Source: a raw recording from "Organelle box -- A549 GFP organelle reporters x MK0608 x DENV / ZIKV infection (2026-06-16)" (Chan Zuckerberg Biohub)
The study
Live A549 human lung adenocarcinoma cells carrying one GFP organelle marker and one mCherry virus reporter are filmed with or without dengue or Zika virus, and with the antiviral MK-0608 (blocks viral genome replication) or its solvent DMSO.

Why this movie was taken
One field of many in a collection comparing organelles across infection and drug arms; not chosen for what it shows. This is dengue virus with DMSO, well C1 (16 fields, which may overlap and are not independent replicates). Top left: GFP-SEC61B (endoplasmic reticulum), maximum projection that may miss part of the cells' depth. Top right: label-free phase, one plane. Bottom left: mCherry pAL40, a dengue infection sensor; from general knowledge, not the record, such sensors are anchored in the endoplasmic reticulum and move into the nucleus once the viral protease cuts them. Bottom right: merge, GFP green, mCherry magenta. Spinning-disk confocal, 0.353 µm per pixel, gamma 0.7, fixed contrast; brightest parts can saturate. No bleaching, drift or focus correction. Four frames, 0, 6, 12 and 18 h after the first; filming began a few hours after virus was added, dose not given. Cells can move, divide or detach unseen between frames.

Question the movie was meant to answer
Do the distributions of the endoplasmic reticulum marker and the sensor, and the cells' appearance, change over 18 h, and if so when and in which cells?

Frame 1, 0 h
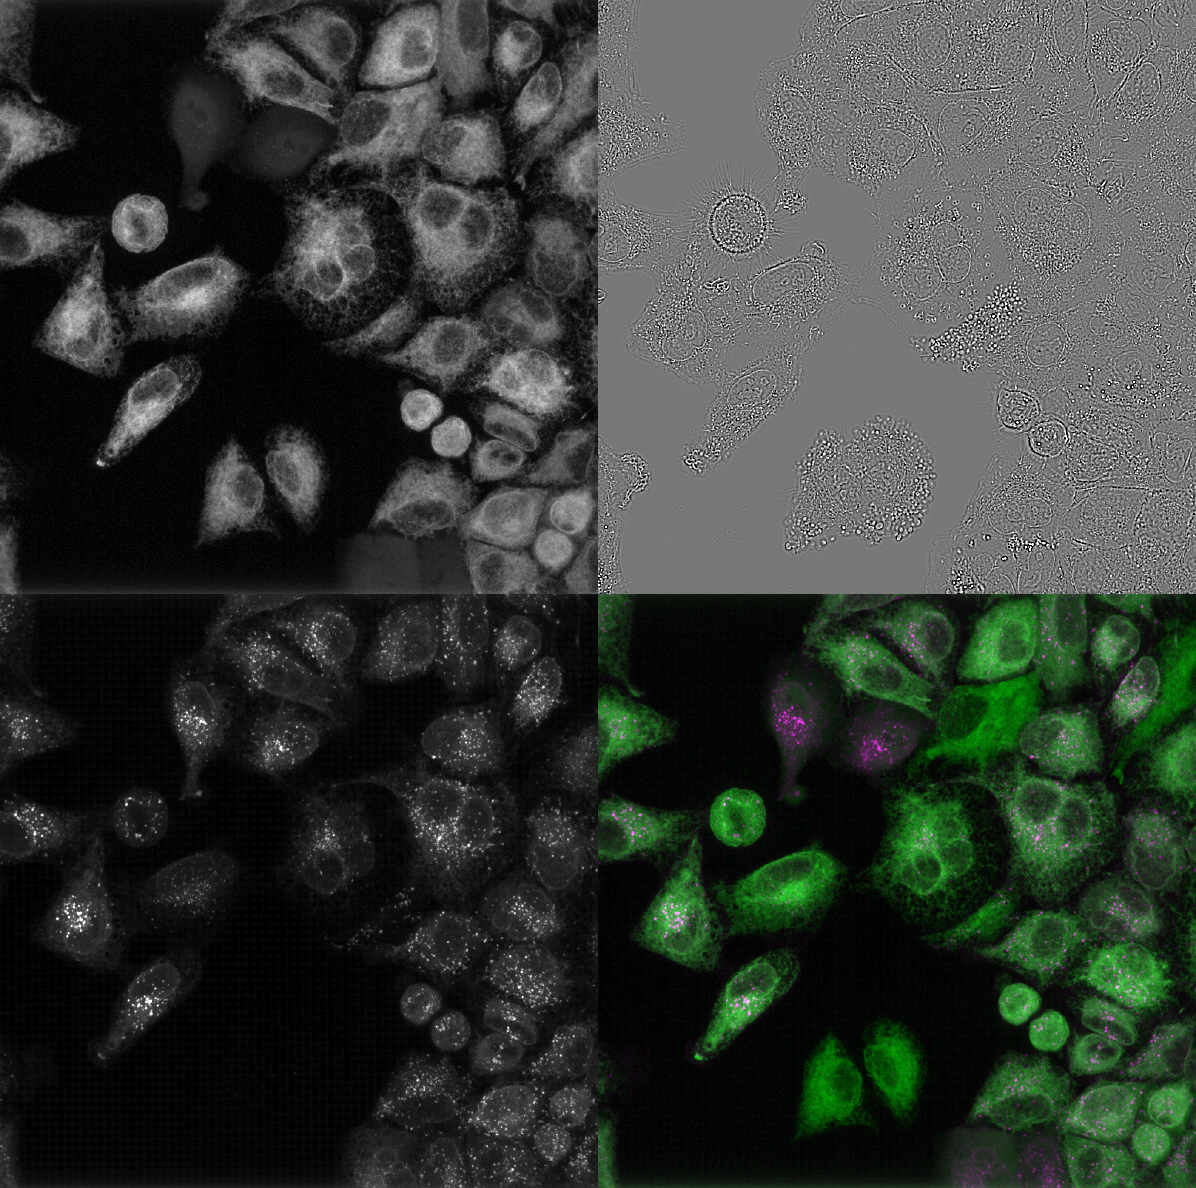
Dengue virus makes its proteins at the endoplasmic reticulum (ER), the organelle these A549 lung epithelial cells label with GFP-SEC61B, a subunit of the protein-translocating channel. In other work, the viral polyprotein is threaded into this membrane, the NS2B-NS3 protease cuts it, and the ER is remodelled into replication compartments. The sensor should exploit that cut: intact it stays on the ER, cleaved it frees mCherry to enter the nucleus. With only DMSO present, nothing blocks genome replication, so the film asks which cells convert the sensor and whether their ER reorganizes.

At this point infection is not yet evident. The ER is a fine network reaching the cell periphery and continuous with sharp nuclear envelopes, clearest in the large, spread cell with more than one nucleus. Sensor outlines many nuclei but leaves their interiors dark, as expected if uncut; its bright perinuclear puncta are probably mCherry collecting in lysosomes or aggregates. Cells already infected but making little protease would look the same.

Expression is uneven: two neighbours carry sensor with little SEC61B, while an isolated pair has SEC61B but almost no sensor and so cannot report infection. The culture is probably still dividing: one rounded cell bristles with retraction fibres, and two small round cells sit together like recent daughters.

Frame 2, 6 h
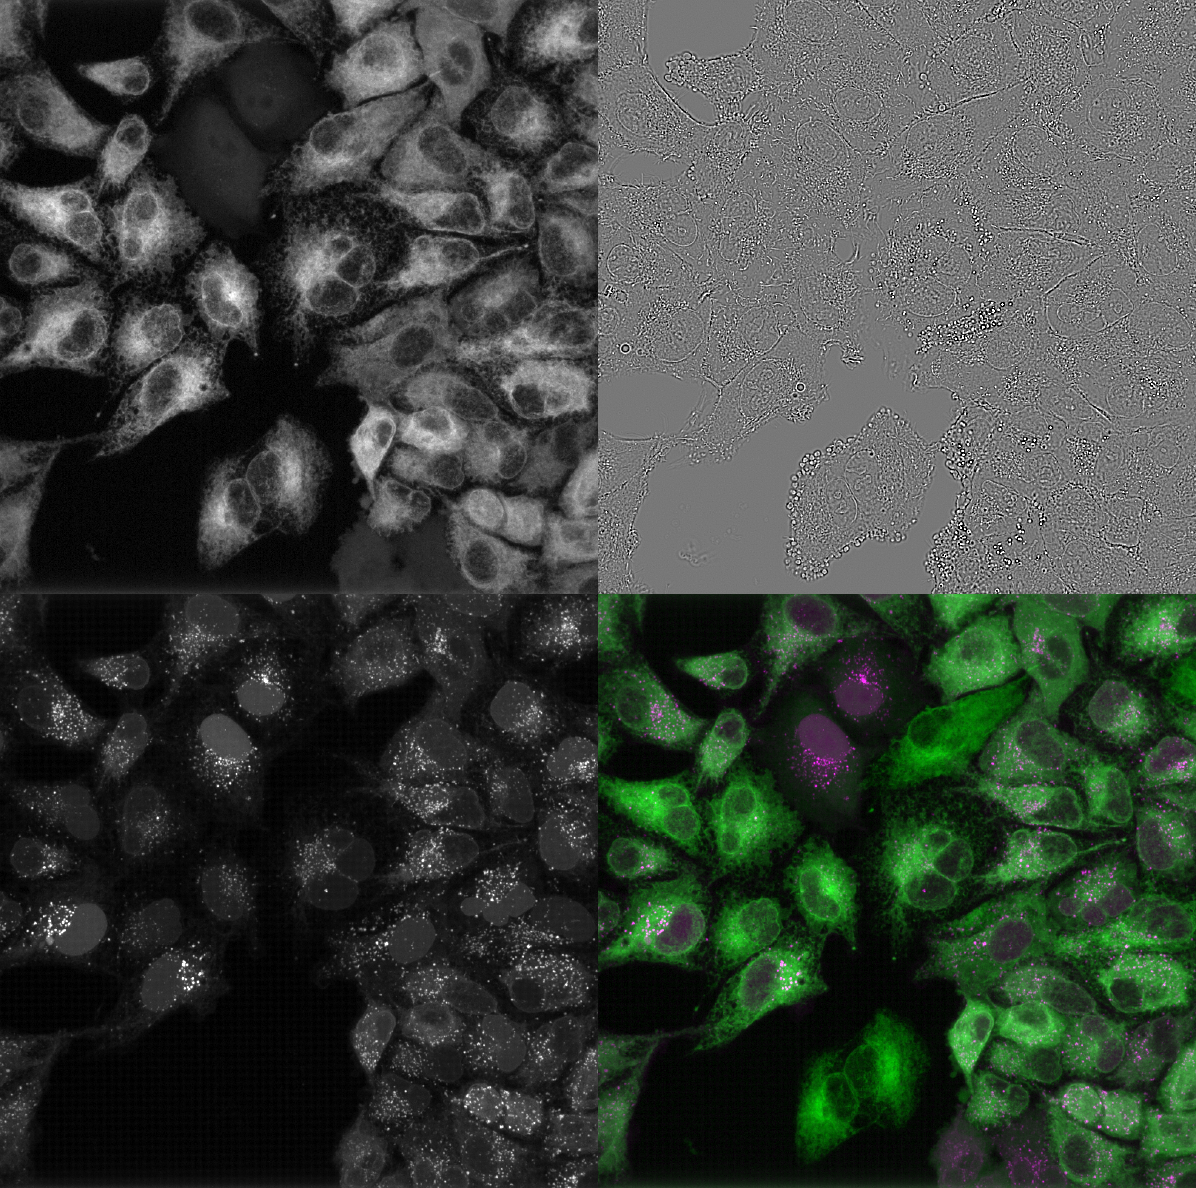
Viral protease has become active in a first subset of cells: cleaved mCherry now stands out in roughly a dozen nuclei. The clearest are the two SEC61B-poor neighbours, probably the same pair as before, whose nuclei have become two to four times brighter. Several cells on both sides of the gap also convert, including one whose nucleus is already lobed. The multinucleate cell's nuclei have hardly brightened and cannot be called. Since the protease is made from the viral genome, converted cells have probably translated it. That does not show they are replicating it, because incoming flavivirus genomes are translated before replication (shown for yellow fever virus in PMC7157815). Nuclear brightness also depends on how much sensor a cell carries, so it does not rank infection. Uninfected cells of the same experiment show no such filling, so non-viral cleavage is unlikely to explain it.

Other cells still have unfilled nuclei, so they may be uninfected, or infected later. Puncta persist in converted cells, which fits mCherry held in lysosomes or aggregates, out of the protease's reach. The SEC61B-only pair remains uninformative.

The ER keeps its peripheral network and sharp nuclear envelopes. A few cells concentrate SEC61B beside the nucleus, but uninfected A549 cells do so too, so this may be simply thicker cytoplasm rather than early remodelling. Cells remain spread and have closed much of the gap, so sensor conversion precedes any obvious damage.

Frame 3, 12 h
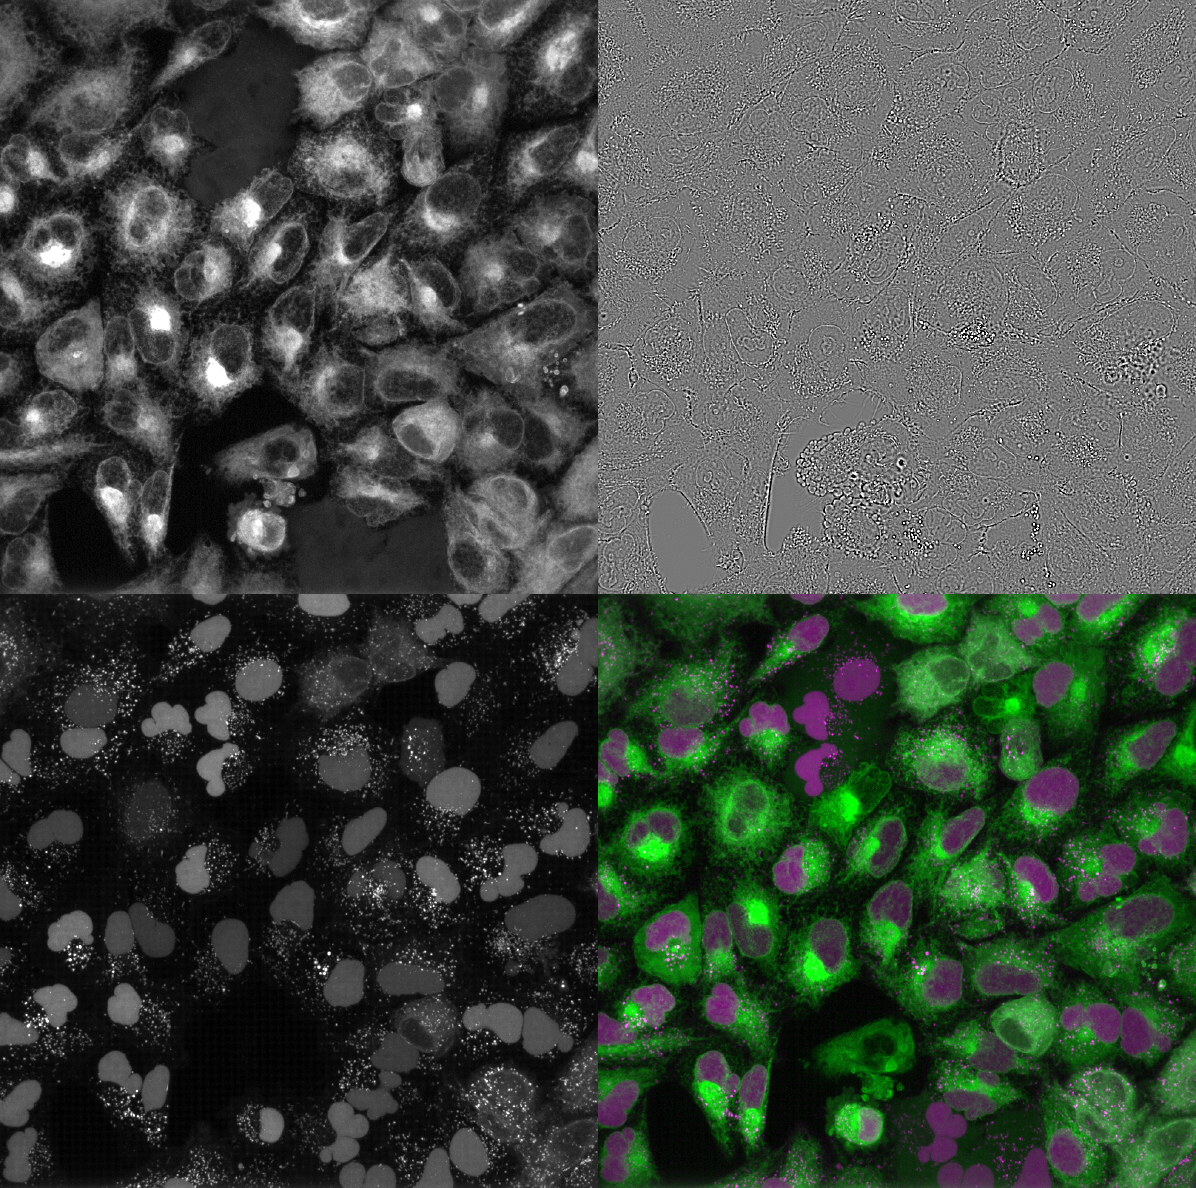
By 12 h, dengue protease activity has spread to most cells, and infection is now reshaping the ER. Cleaved mCherry fills most nuclei, and the sensor haze over the cytoplasm has fallen to about half, as expected if the ER-held pool is being cut and moved rather than simply made in larger amounts. SEC61B gathers into a dense mass beside the nucleus, leaving a fainter peripheral network; masses of this kind have roughly tripled since 6 h. In Zika-infected cells, similar perinuclear ER aggregates are enriched in viral proteins and double-stranded RNA (PMC10754076). These dengue masses may likewise hold replication compartments, though SEC61B alone cannot identify them.

Many masses sit against indented or lobed nuclei, perhaps deformed by packed membrane or a rearranged cytoskeleton. Some converted cells still have spread ER, suggesting that conversion can precede compaction. Conversely, a few sensor-bearing cells keep unfilled nuclei and no dense mass. Two cells with almost no sensor do have one, so they are probably infected but unable to report it.

At the remaining gap, one SEC61B-only cell lies beside SEC61B-bearing fragments, and its former partner is no longer evident, so that partner may have died; the cause is unclear. A small rounded cell next to them is converted and compacted but still whole. A second patch of fragments lies over a large spread cell on the other side of the field. Another rounded cell has mCherry throughout and no visible nuclear envelope, so it is probably in mitosis. Most other cells remain spread.

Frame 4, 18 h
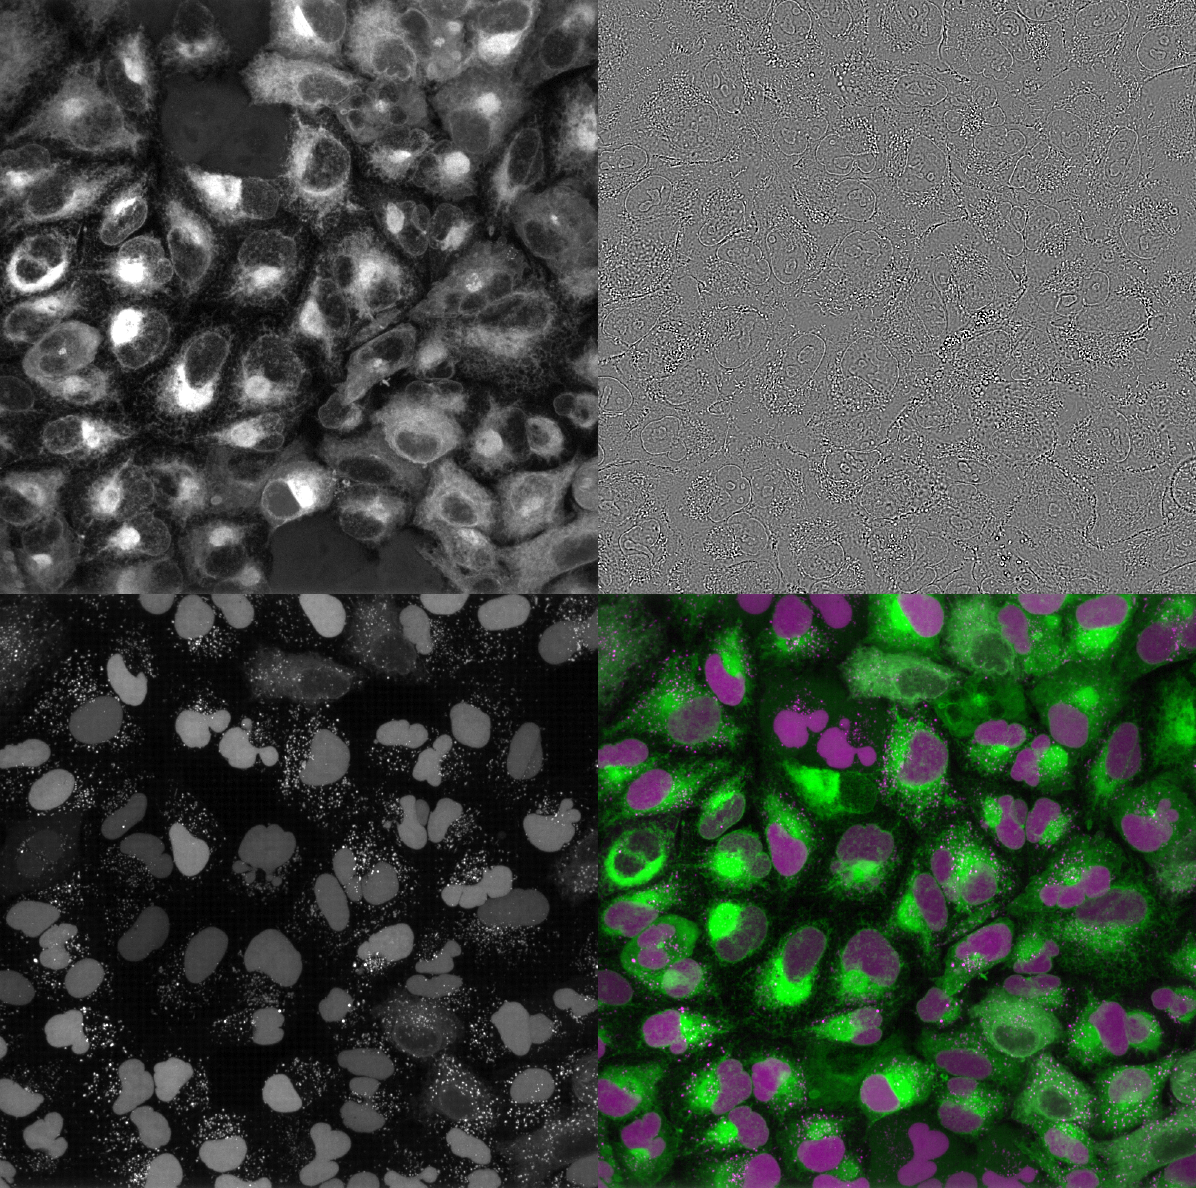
Infection now looks close to saturation: few sensor-bearing cells remained to convert, and the main change since 12 h is that already converted cells deepen their response. Nuclear mCherry is about 40% brighter as more sensor is cleaved and imported, and the SEC61B masses beside the nuclei are brighter and denser, with only slightly more of them. Across the film, sensor cleavage comes first and ER compaction follows, as expected if protease appears early and membrane remodelling builds with viral product.

A small minority of about seven cells, near the upper SEC61B-poor cells, toward the lower right and at the field edges, still keep sensor on a spread ER around unfilled nuclei with no dense mass. They may be uninfected or restricting the virus. Their normal ER beside remodelled neighbours argues against a culture-wide effect of time or imaging. A rounded, probably dividing cell sits beside the lower-right group.

Many filled nuclei are strongly lobed, some with small buds. The SEC61B-poor cells show this too, so high SEC61B expression is not required; abnormal division could contribute alongside packed membrane.

Neighbours have closed the lower gap. The small rounded cell there is no longer identifiable; a well-spread cell close by has a similarly bright nucleus flattened by an ER mass, so it may have respread rather than died. Most infected cells remain attached and spread, with remodelling outpacing overt death.

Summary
Dengue translates its polyprotein at the endoplasmic reticulum (ER), and in other work the viral protease processes it there before membranes are remodelled for replication. The sensor should report the protease step by releasing mCherry to the nucleus, while GFP-SEC61B reports ER organization. At 0 h, sensor outlined unfilled nuclei and the ER formed a spread network, so infection was not yet evident. By 6 h, roughly a dozen nuclei had filled with mCherry while most ER stayed spread. By 12 h, most nuclei were filled, the sensor haze over the cytoplasm had dropped by half, and many cells had gathered SEC61B into a dense mass beside the nucleus, often against an indentation. By 18 h, nearly all sensor-bearing cells had converted, nuclear mCherry was brighter still and the masses were denser, though only slightly more numerous. About seven unconverted cells kept a spread ER. The cells closed the gaps by division, migration or spreading, and most stayed attached; two patches of cell fragments at 12 h were the only sign of death.

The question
Yes for this field; the comparison between arms is limited to one well each. Both distributions change. Sensor moves into nuclei between 0 and 6 h in a subset of cells, including the SEC61B-poor pair, and in most cells by 12 h. SEC61B compaction is not distinguishable from normal variation at 6 h, clear at 12 h and stronger at 18 h, mostly in converted cells but also in some sensor-poor ones. Strongly lobed nuclei are common from 12 h, though occasional lobed nuclei were already present, while phase shows an intact cell layer at 18 h. The order, conversion before compaction, is clear for the population but rarely traceable in single cells across 6 h gaps. Another field of the same well behaves the same way. Two uninfected DMSO fields show neither change through 18 h, so virus is the likely cause. In two MK-0608 fields of infected cells, conversion appears mainly at 12–18 h, is weaker, and few dense ER masses form.

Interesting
1. MK-0608 separates the two responses: many nuclei still convert by 18 h, but dense ER masses number only 3 and 10 per field, like the 5 and 7 of uninfected cells, against 42 here. Translation of incoming genomes, which yellow fever virus carries out before replication (PMC7157815), or residual replication could supply enough protease, whereas compaction may need far more viral product. A delay alone could also explain it. Filming longer, with NS3 and double-stranded RNA staining at several doses, would tell.

2. About 30% of filled nuclear outlines are deeply indented or lobed at 18 h, against 4–8% in the MK-0608 fields, and SEC61B-poor cells show it too. Touching nuclei add some error. Packed ER, faulty division or cytoskeletal pulling could deform them; Zika gathers actin, microtubules and vimentin around the nucleus (PMC10766649). The excess is clear, its cause uncertain. Filming every 10 minutes with DNA, lamin and microtubule labels would separate these.

3. A few sensor-bearing cells stay unconverted with spread ER at 18 h, some grouped at the lower right. They may have escaped entry, mounted an interferon response or descend from a resistant cell. I am fairly sure they lack strong protease activity, but not that they are uninfected. Staining viral RNA, NS3 and interferon-induced proteins, with lineage tracking, would tell.

